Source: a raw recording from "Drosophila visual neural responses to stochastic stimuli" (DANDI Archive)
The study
The authors image neurons of the motion-detection circuit in the optic lobe of living fruit flies by two-photon microscopy during visual stimulation. They alter ion channel expression in single cell types to ask how input timing sets the speed tuning of motion detection. T4 cells (light edges) receive excitation from Mi1 and Tm3 and inhibition from Mi4 and CT1.

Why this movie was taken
It is one of many recordings, collected to measure visual responses of individual cell types with and without manipulation. This is a female control fly (Mi1_GC6f, no manipulation listed). The single greyscale panel shows GCaMP6f in Mi1 neurons (930 nm excitation), brighter when calcium rises. The excerpt is raw frames 1897-2676 of 10105, 4 averaged per frame: 195 frames, 0 to 59.69 s, assuming 13 Hz (the series header says 3 Hz, taken as an error). Averaging blurs fast changes. Contrast is fixed; 1 px smoothing; enlarged 2x; scale and orientation unknown. Stored frames appear already motion-corrected, so black margins and jumps may occur; bleaching is uncorrected. Horizontal stripes or uniform flicker are probably stray stimulus light. The stimulus in this clip is not stored, and the clip was not chosen for its content.

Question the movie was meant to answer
Does Mi1 fluorescence change during the visual session, and if so where, when and how similarly across the field?

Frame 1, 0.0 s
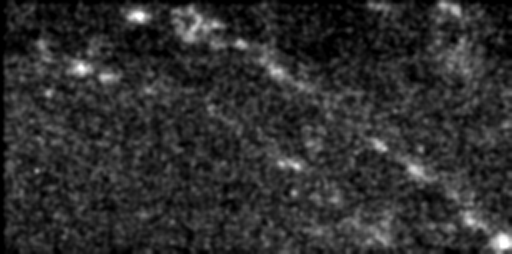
Mi1 neurons carry light-increment signals into the fly's motion detector. From other work, each medulla column holds one Mi1, a slender cell with arbors stacked in several layers. Photoreceptors drive L1, whose glutamate inhibits Mi1; when light brightens, L1 hyperpolarizes, Mi1 is released from that inhibition and depolarizes, and calcium enters. Its deep medulla terminals then release acetylcholine onto T4 dendrites, where the timing of this excitation against Tm3, Mi4 and CT1 input helps set speed tuning. This control fly, with no listed channel manipulation, shows how unaltered Mi1 cells respond during a visual session, with GCaMP6f reporting calcium more slowly than the voltage itself changes.

At this moment the Mi1 processes carry patchy signal. Several compact swellings line up as an oblique, interrupted band, as expected if arbors or terminals of neighbouring columns share one medulla layer; shorter fragments beside it are probably other arbors or neurites of the same population. Which layer this is cannot be told here. The surrounding neuropil is dim, partly because most of its cells are unlabelled. Brighter swellings may hold more calcium, more indicator or simply sit better in focus, so one frame cannot separate resting from active cells. Their changes over time will be the test.

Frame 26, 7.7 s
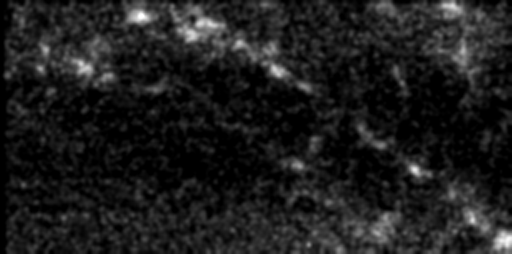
The Mi1 population shows no clear calcium event over these eight seconds. The same swellings stay lit along the oblique row and in the shorter fragments beside it; their brightness wavers no more than photon noise predicts, without a shared rise or a wave passing from column to column. The steady pattern probably reflects indicator content and focus plus resting calcium.

Fine background stripes fill the field from 0.6 to about 4.9 s, then give way at 5.2 s to broad bands that change from moment to moment. If this is stray stimulus light, the display switched from a steady to a fluctuating pattern, yet the summed Mi1 signal after the switch is within 1% of that before it. In another control fly recorded the same way, Mi1 fluorescence in one medulla layer is 1.5 to 1.8 times higher when such bands replace stripes, so this indicator and averaging do not hide an ordinary Mi1 response.

The background darkens across the middle at 7.7 s while the swellings within the dark zone stay bright, so the change is in stray light rather than in Mi1 calcium.

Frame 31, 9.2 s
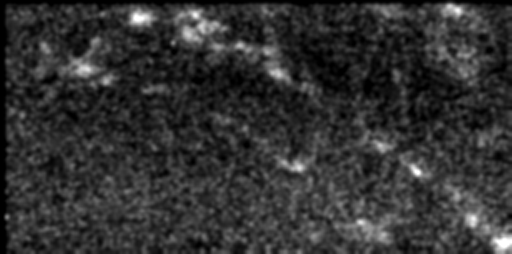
The Mi1 cells still show no calcium response that stands out from the noise. Swellings along the oblique row, and the processes joining them, brighten and fade within a few tenths of a second. The stretch in the middle of the row, for instance, looks continuous at 8.3 s, beaded at 8.9 s and weaker at its far end at 9.2 s. None of these changes persists or spreads to neighbouring columns, and photon noise alone gives flicker this large. The whole population dims together by about 8% at 8.6 s and is back 0.3 s later; a loss and full recovery that brief looks more like a blurred image than a calcium fall, though that is a guess.

The dark background zone shifts and fades repeatedly while the swellings keep their places and stay lit, which strengthens the stray-light reading. If that light comes from the stimulus, the screen is changing on a subsecond scale. A responding Mi1 population should show this even at this averaging, because in another control fly Mi1 calcium climbs and fluctuates visibly during such periods. Here it does neither.

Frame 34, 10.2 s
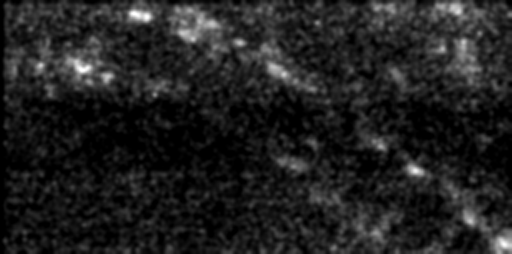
The Mi1 cells again show no calcium event. The arbor cluster set apart from the oblique row comes closest: its core and the small swelling beside it stay lit throughout, while a thin side process, distinct at 9.2 s, is lost by 9.5 s and only faintly suggested afterwards. A neurite cannot retract in 0.3 s, and GCaMP6f usually needs a few tenths of a second to decay. A process this dim sits close to the photon noise, which can hide it from one moment to the next, so no movement or calcium fall is needed to explain its loss.

When the background around this cluster and the upper row goes dark at 9.8 s, the swellings and linking processes remain, so they carry real indicator signal. An isolated fragment below the row looks weaker at 10.2 s, just as the dark zone covers it. With the local background subtracted, its own signal is only about one standard deviation below its average, so most of the apparent dimming is lost stray light plus noise.

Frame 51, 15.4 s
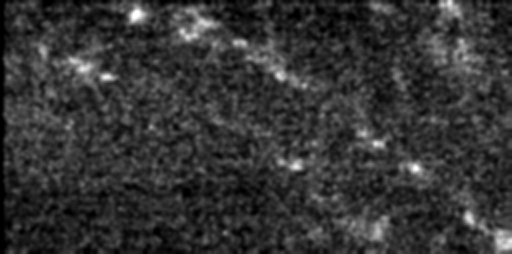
The Mi1 population still shows no shared calcium rise. Swellings along the oblique row keep their places and waver independently. The isolated fragment below the row looks like an elongated streak at 12.9 s and a compact spot at 13.5 and 15.4 s, but with the background subtracted its signal stays within about one standard deviation of its average and is slightly above it at 14.5 s. Its outline therefore varies through noise, without a local calcium event.

An arbor high in the row repeatedly appears as a ring around a dim core, clearest at 11.1 and 14.5 s. Mi1 branches probably surround unlabelled neurites there.

The broad dark background gives way to fine stripes at 10.5 s, and these end at 15.4 s with more even haze. Stripes and bands have so far each lasted about five seconds, as a programmed stimulus alternating between a steady and a fluctuating screen would do. Mi1 calcium shows no visible step at either switch, although in another control fly Mi1 brightens in each banded period and dims in each striped one.

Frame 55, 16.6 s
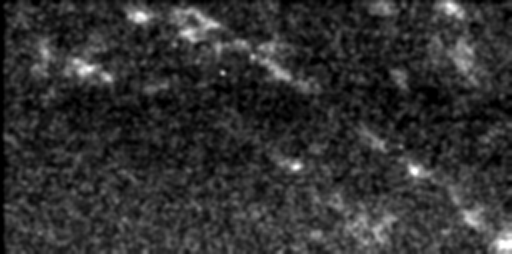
The Mi1 cells hold their calcium signal nearly steady through the strongest background darkening of this recent stretch. Darkness takes the lower field at 15.7 s and most of the field at 16.0 s, then haze returns, mainly below, by 16.6 s. At 16.0 s the ring-shaped arbor, the row swellings and the set-apart cluster all stay lit against almost black surroundings, so most of the earlier diffuse haze was stray light rather than labelled neuropil.

If the screen really dimmed and then brightened, an ON cell such as Mi1 should lose, then regain, depolarizing drive. No matching fall and rise stands out. A single brief dimming might escape GCaMP6f, but the banded period as a whole should not, since Mi1 in another control fly brightens throughout such periods. These columns may view points outside the screen, or may not be responding.

The isolated fragment and several lower-row swellings look weak and smeared at 15.7 s and sharper by 16.0 s. These are one-frame changes of the size photon noise produces, and they do not show that the brain moved or that calcium dipped.

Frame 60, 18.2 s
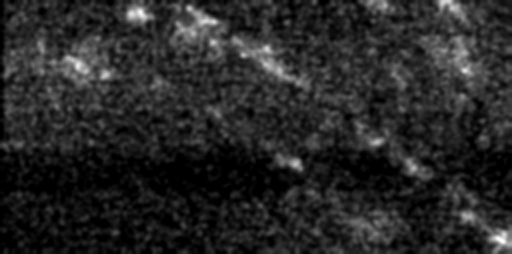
The Mi1 population still shows no shared calcium rise or fall. The isolated fragment changes most: bright at 16.6 s, nearly lost at 16.9 s, back at 17.2 s, weak at 17.8 s and clear again at 18.2 s. GCaMP6f could dim substantially in 0.3 s, but these ups and downs are as large as photon noise predicts for so small a structure, and each value says nothing about the next, whereas a calcium signal should carry over between neighbouring moments. The nearest row swelling changes from a compact spot to a streak and then a doublet by 17.2 s, probably for the same reason. The upper row and the set-apart cluster do not follow the fragment.

At 18.2 s the fragment is clear inside a nearly black band, so its signal does not depend on stray light. Because the microscope scans line by line, the band marks when light reached the detector, not which columns were darkened. If that light is the stimulus, it varies within a single scan; Mi1 calcium would follow only the slower part of it, as it does in another control fly.

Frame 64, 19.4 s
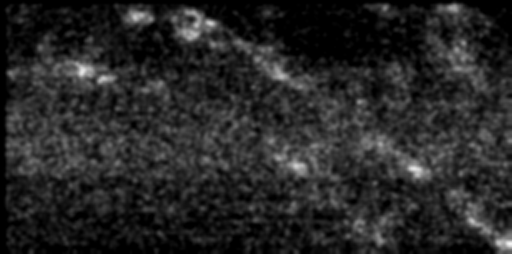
The Mi1 cells hold their calcium signal without a lasting shared rise or fall, and no change passes from column to column. The isolated fragment is weak at 18.5 s, clear by 18.8 s, compact at 19.1 s and softer at 19.4 s, but with the background subtracted it never strays more than about one standard deviation from its average, so this is noise rather than a local calcium rise.

The population as a whole reads about 8% low at 19.4 s. A dip so brief, with no slow recovery of the kind GCaMP6f would impose, is more likely an imaging fluctuation than a calcium fall.

Beside the set-apart cluster, a short side process stands out at 18.8 s and is faint again by 19.1 s; a neurite cannot change that fast, and a stable one this dim can be masked by noise.

The ring-shaped arbor is clear at 18.8 s and again at 19.4 s, when its surroundings are dark. Its repeated return supports a stable Mi1 arbor around an unlabelled core, probably other neurites.

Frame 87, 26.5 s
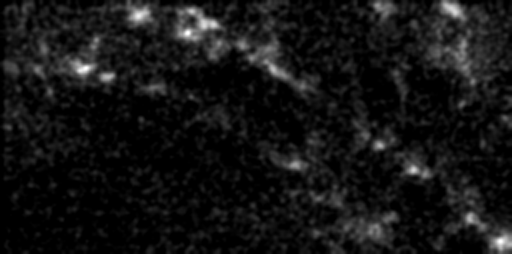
The Mi1 cells again hold their calcium signal without a shared rise, fall or spread between columns, even as the stray light changes character twice more. Fine background stripes run from about 20.5 to 25.2 s, then broad bands return, and most of the field is dark at 26.5 s. Stripes and bands keep alternating at about five seconds each, so this is probably the programmed visual stimulus, and Mi1 should be driven once per cycle. Yet its mean signal in the striped period is only about 2% lower than in the banded period before it, too little to tell from ordinary variation, whereas in another control fly Mi1 differs by half or more.

In the set-apart cluster, the core looks softer at 22.8 and 25.2 s and brighter than its neighbour at 26.5 s, but both swellings stay within about one standard deviation of their averages, so no opposed calcium change can be claimed.

A faint thin process stands between the row and the neighbouring broad arbor at 26.5 s, where one was also hinted at 21.8 s. It is probably a stable Mi1 neurite, since averaging over several seconds keeps it in place.

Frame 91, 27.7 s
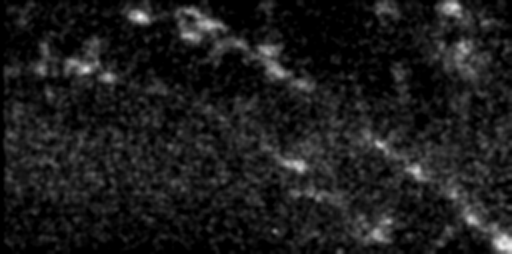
The Mi1 cells still show no shared calcium rise or fall, even as the haze jumps up by 26.8 s and then thins unevenly. The clearest impression is anatomical: by 27.7 s, faint processes join swellings of the lower row into a nearly continuous thread, where 0.3 s earlier they stood apart. Neurites cannot grow that fast, and averaging over these few seconds shows the thread in place, so it is probably a permanent connection that noise breaks up in single moments. It may be made of side branches of neighbouring columns' arbors meeting within one layer.

The isolated fragment and the nearest row swellings appear to change in opposite directions. At 27.4 s the fragment is a weak curve while those swellings are compact and bright; at 27.7 s the fragment is bright and they soften. Two such moments are expected by chance when each structure flickers independently with photon noise, so they show neither uneven focus nor out-of-step columns.

The thin process beside the broad arbor returns at 27.7 s as a shorter patch; it too is present throughout in the averaged signal.

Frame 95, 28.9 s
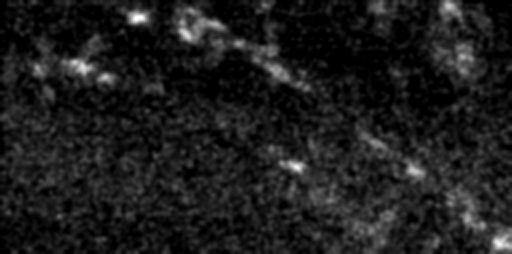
The Mi1 cells still show no shared calcium rise, fall or spread between columns. The isolated fragment is a small spot at 28.0 s, a diffuse smear and clearly dimmer at 28.3 s, near its average at 28.6 s and compact and bright at 28.9 s. The swing is large in outline and brightness, but it reverses from one moment to the next and stays within the photon noise of so small a structure; a calcium dip recorded by GCaMP6f should fade and recover over several moments.

The opposition suspected at 27.4 and 27.7 s does not hold up: one row swelling is a little bright and another a little dim when the fragment is weakest at 28.3 s, and both are close to average when it peaks at 28.9 s. Fragment and row are better read as varying independently.

The lower row's thread looks broken by 28.0 s and partly rejoined afterwards, as a dim but stable process would under noise. The upper row and set-apart cluster stay lit as the haze rises and thins, so their resting signal remains steady.

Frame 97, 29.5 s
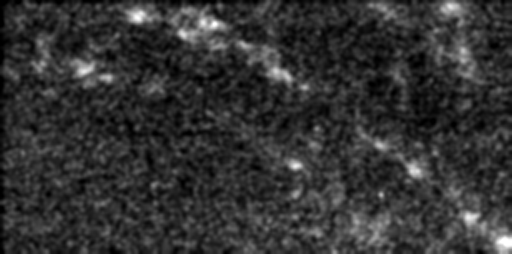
The Mi1 cells still show no shared calcium rise or fall. The isolated fragment stays fairly bright but shrinks from a streak with a side extension at 29.2 s to a round spot at 29.5 s, when a small second swelling appears below it. A very faint line also leads into the fragment from the side of the set-apart cluster, running roughly parallel to the main row. Averaged over the surrounding five seconds this line persists, so it is probably a thin Mi1 process that belongs with the fragment, and the fragment is less isolated than it looks.

Along the lower row, a diffuse arbor near its end condenses into a bright spot by 29.5 s, and its neighbours also look sharper while the fragment remains bright, further evidence that row and fragment vary independently. In the ring-shaped arbor, the brightest part moves to the opposite side within 0.6 s while the signal of the whole ring stays within one standard deviation of its average, as photon noise spread over a steady arbor would look; no column-wide response is needed.

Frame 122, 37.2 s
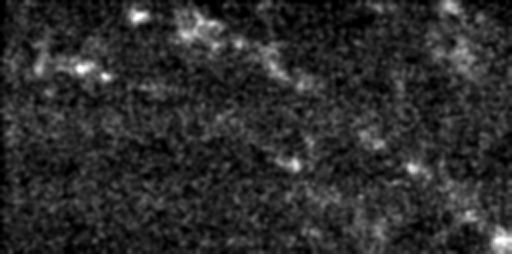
The Mi1 cells still show no shared calcium rise or fall over these eight seconds, and nothing spreads between columns. Background stripes run from 30.5 to 35.1 s and give way to bands from about 35.5 s, continuing the five-second alternation. Mi1 signal averages within 1% of the same level before and after the switch, so if this light is the stimulus, these cells do not follow it.

The isolated fragment is faint at 30.8 s, near its average by 32.0 s and bright at 34.8 and 37.2 s, but photon noise alone makes it vary that much. At 33.2 s the thin line again leads into it from the side of the set-apart cluster, supporting a real Mi1 branch there.

At 36.0 s a faint process nearly bridges the upper and lower row, then is lost by 37.2 s, while the lower row's end swelling alternates between spot and streak. Averaging over several seconds keeps these neurites in place, so their coming and going is probably noise. The ring-shaped arbor's dim core, clear from 33.2 to 34.8 s, looks partly filled at 37.2 s, probably for the same reason.

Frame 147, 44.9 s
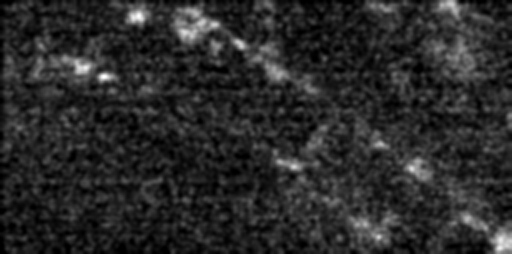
The Mi1 cells still show no shared calcium rise or fall, but their anatomy becomes clearer. When the haze thins at 39.7 s, a dim, broken line runs from the set-apart cluster through the "isolated" fragment to a diffuse arbor beyond it, roughly parallel to the main row. Averaged over five seconds it is continuous, so the fragment is part of a second Mi1 layer, fitting the known stacked arbors. At 44.9 s a faint process beside the fragment reaches toward the main row, and the averaged signal keeps a small swelling there too; it is probably a neurite passing between the two layers. Other control flies show the same plan, two parallel bands with thin processes running across them.

Bands give way to stripes at about 40.5 s with no step in Mi1 signal. The fragment, the main row's end swelling and its neighbour vary in outline from moment to moment, within photon noise. The diffuse arbor looks brighter at 44.9 s, about 1.7 standard deviations above its average, so a local calcium rise is possible, but it has yet to persist.

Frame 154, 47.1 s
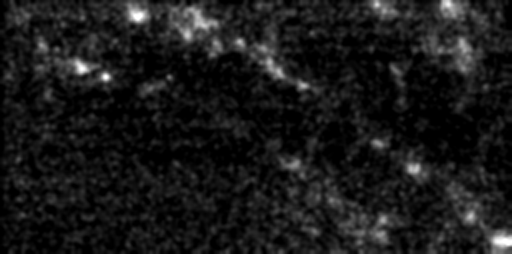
The Mi1 cells still show no shared calcium rise or fall through two seconds of stripes, drifting haze and near-darkness. The background turns from stripes to bands at 45.5 s, again on the five-second schedule, without a step in the swellings. The diffuse arbor that looked brighter at 44.9 s is weaker by 45.2 s and only wavers afterwards, so that possible local calcium rise did not persist. In the set-apart cluster, the small swelling is a little dim at 45.5 s and compact and bright at 47.1 s, while its core stays lit; it moves no more than about one standard deviation, so noise is likelier than repeated calcium events.

The second arbor layer gains support: a short process between the cluster and the fragment shows at 46.2 s and again at 47.1 s, when a faint trail also leads from the fragment to the diffuse arbor. The link beside the fragment is above its average at 45.2 s and dim later, but averaging over these seconds still shows it, so it remains credible. At 46.8 s a thin thread nearly bridges the upper and lower row, as at 36.0 s, consistent with both belonging to one layer.

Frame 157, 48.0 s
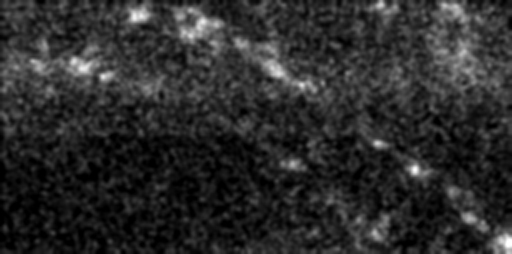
The Mi1 cells still show no shared calcium rise or fall. Haze covers the upper field at 47.4 s, moves to the lower field at 47.7 s and is back above at 48.0 s. The broad arbor looks brighter only when haze lies over it, so added stray light explains that better than calcium. The thin process beside it shows at 47.1 and 47.7 s and is lost in the haze between and after, so here masking probably matters most.

On the outer side of the set-apart cluster, a thin curved process stands out at 47.7 s and is a short diffuse patch by 48.0 s. It is probably a permanent Mi1 neurite, since it keeps its place when these seconds are averaged, and noise plus returning haze can hide it. The fragment brightens at 47.4 s and is slightly below its average at 48.0 s, within photon noise, so no local calcium rise is shown. Faint threads between several lower-row swellings reappear, again fitting stable branches within one layer.

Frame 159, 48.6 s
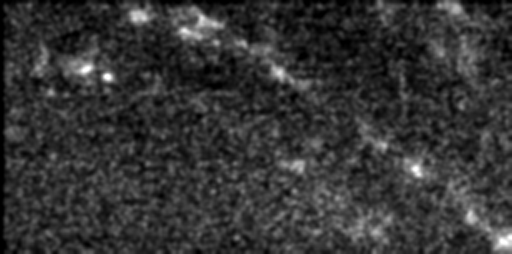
The Mi1 cells still show no shared calcium rise or fall. The change most worth following is in the set-apart cluster, where the small swelling goes from soft at 48.0 s to elongated at 48.3 s and a compact bright spot at 48.6 s. With the background subtracted it passes from slightly below its average to more than two standard deviations above it over these three moments, a steadier climb than the usual flicker, while the core beside it and the fragment stay near their averages. A local calcium rise is therefore possible but would have to persist.

A narrow dark margin at the edge of the field at 48.6 s reflects the sideways correction of brain movement. Such margins have come and gone throughout and have been wider, as at 8.3 s, so this one is not special evidence of a focus change.

The fragment lengthens at 48.3 s and is a blocky patch by 48.6 s, close to its average brightness. The broad arbor fades as haze leaves it, again fitting stray light. The thin process beside it is clear at 48.6 s but not at 48.3 s, as expected for a dim, stable neurite in noise.

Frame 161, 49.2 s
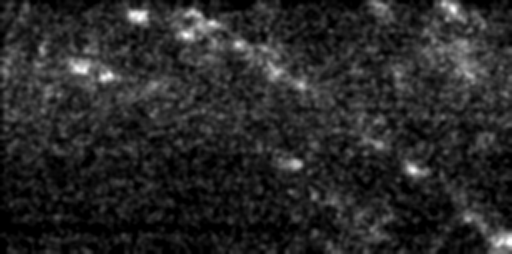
One small part of the Mi1 population now looks persistently brighter. In the set-apart cluster, the small swelling, already bright at 48.6 s, stays so at 48.9 s and reaches its highest value at 49.2 s even as its outline broadens, roughly a quarter above its usual level. Lasting about a second, longer than the usual flicker, and measured against its immediate surroundings, this is the best candidate so far for a local calcium rise. It does not spread: the core exceeds its average clearly only at 48.9 s, the lower row is near average, and the diffuse arbor dips at 49.2 s. Because it involves one swelling and did not recur in earlier banded periods, chance or slight movement cannot be excluded, and it is not a clear visual response.

The fragment goes from a weak patch to a bright spot with a side lobe at 48.9 s, then a bright-ended streak at 49.2 s, within photon noise. At 49.2 s a diffuse streak leads from the small swelling toward the fragment, and faint beads lie between the fragment and the diffuse arbor, further support for a second Mi1 arbor layer.

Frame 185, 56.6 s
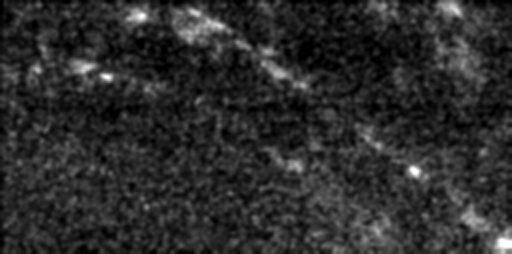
The Mi1 cells still show no shared calcium rise or fall. Background stripes return at about 50.5 s, strengthen to 52.9 s and give way to smoother bands from 55.5 s, and again Mi1 signal shows no step of the kind another control fly gives at each such switch. The brightening of the small swelling in the set-apart cluster is over by 49.8 s, when it is back at its usual level, so it lasted about a second and a half.

Single moments differ in detail: the upper row looks like a continuous thread at 50.5 and 56.6 s and more beaded between, and the ring-shaped arbor's core looks open at 52.9 and 54.2 s. Averaged over five seconds, however, row and ring look the same as before, so these differences are probably photon noise rather than tissue moving through depth or coordinated calcium changes.

The cluster's core is brighter at 55.4 s when its small swelling is weaker, and this reverses by 56.6 s, but each change is within ordinary flicker. Faint signal again extends from that swelling toward the fragment, fitting the second arbor layer.

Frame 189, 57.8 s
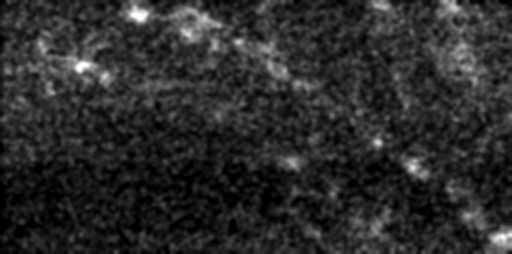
The Mi1 cells still show no shared calcium rise or fall, and the link beside the fragment remains visible. A faint patch between the fragment and the main row recurs in nearly the same place from 56.6 to 57.5 s and is only hinted at 57.8 s. At 57.2 s weak signal joins it to the fragment, and in the dark at 57.5 s it is a short process. Averaged over these seconds, it continues from the fragment toward the main row, so it is probably a real Mi1 neurite crossing between the layers, as thin processes do in other control flies.

The fragment goes from tailed to compact, to streaked, to a bright spot at 57.5 s, then is near its average at 57.8 s. That peak comes in low haze, so stray light did not cause it, but a one-moment peak of two standard deviations is within photon noise. The set-apart cluster's core outshines its small swelling at 56.9 s, and thin side processes fan out from it at 57.8 s; these recur in averages of the whole clip so far and are probably permanent branches.

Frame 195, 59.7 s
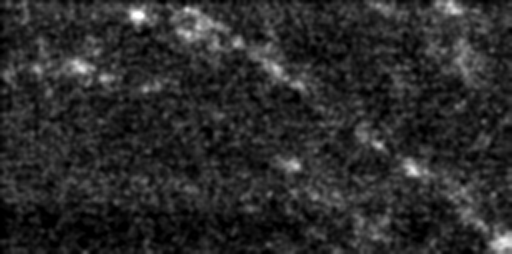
The Mi1 cells end the clip much as they began. Parts of the upper row and the arbor at the field's edge read about 5 to 17% below their usual level over the last three seconds, while the fragment is unchanged; a slight shift of the tissue could do this, and it is too small and late to call a response. The first lower-row swelling alternates between spot and streak, and the fragment wavers, both within photon noise. A short process between the set-apart cluster and fragment at 59.7 s further supports a second arbor layer.

Over this minute the background alternated six times between about five seconds of stripes and five of bands, probably the stimulus schedule. Averaged over these cycles, Mi1 signal in bands differs from that in stripes by -0.6 ± 0.5%, and no part of the field differs convincingly. In another control fly, Mi1 in one layer rises 1.5 to 1.8 times in the banded periods, and another recording from this same fly also brightens then. Slow indicator or averaging therefore does not explain the flat signal. These columns may look outside the screen or may not be responding; the clip cannot say which.

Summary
Mi1 neurons relay light increments to T4. From other work, brightening releases Mi1 from L1's glutamatergic inhibition, with GABAergic inhibition also shaping its ON response (PMC6845231); it depolarizes, calcium enters its terminals and acetylcholine excites T4. GCaMP6f reports that calcium more slowly than the voltage changes.

Here the Mi1 population kept a nearly steady signal from 0.0 to 59.7 s, with no lasting shared rise, fall or spread. The same swellings, probably arbors of neighbouring columns sharing one layer, stayed lit in an oblique row, even when the background went dark at 16.0 s. That background, probably stray stimulus light, alternated about every five seconds between fine stripes and broad moving bands, with switches near 5.2, 10.5, 15.4, 20.4, 25.5, 30.6, 35.4, 40.6, 45.5, 50.5 and 55.5 s. Mi1 signal did not follow it. The fragment beside the row looked most variable (nearly lost at 16.9 s, bright at 28.9 s), but its flicker, like that of the other swellings, equals photon noise, and five-second averages show the same arbors and thin branches throughout. Neither calcium events nor focus drift are needed to explain it.

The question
Mi1 fluorescence shows no clear visually driven change. Taking stripes and bands as the stimulus cycle, Mi1 signal in bands differs from stripes by -0.6 ± 0.5% over six cycles, and no part of the field responds convincingly. The method can see a response: in another control fly Mi1 in one layer and in thin crossing processes rises 1.5 to 1.8 times in the bands, and another recording from this same fly also brightens then. So slow indicator and averaging are not the reason. These columns may view points off the screen, may be unresponsive, or their signal here may carry little calcium-dependent fluorescence. The best local candidate is the small swelling of the set-apart cluster, about a quarter brighter from 48.3 to 49.5 s; it stood alone and did not repeat with the cycle. How similarly columns respond cannot be judged, since no response was identified, and the stimulus itself is inferred, not recorded.

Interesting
1. Mi1 arbors form a second layer. A thin line joins the set-apart cluster, fragment and diffuse arbor, roughly parallel to the main row (39.7 s), and is present in every five-second average; thin processes, including one beside the fragment, run between the layers. Other control flies show the same two bands with crossing processes. Fairly sure of two layers; which medulla strata they are is unknown, and a z-stack with a neuropil marker would tell.

2. One Mi1 arbor surrounds a dim core (14.5, 16.6, 28.9 s), also open in averages over the whole clip; another control fly shows several such rings. Its branches may wrap unlabelled column neurites. The ring is certain, its contents are not; co-labelling L1 or Tm3, or comparison with electron microscopy, would test this.

3. The same fly responds in one recording and not in this one. This could reflect receptive fields beyond the screen, a different plane, or loss of responsiveness; low confidence in any. Logged flashes across the whole visual field in this plane, with a calcium-insensitive red marker in Mi1, would separate them.

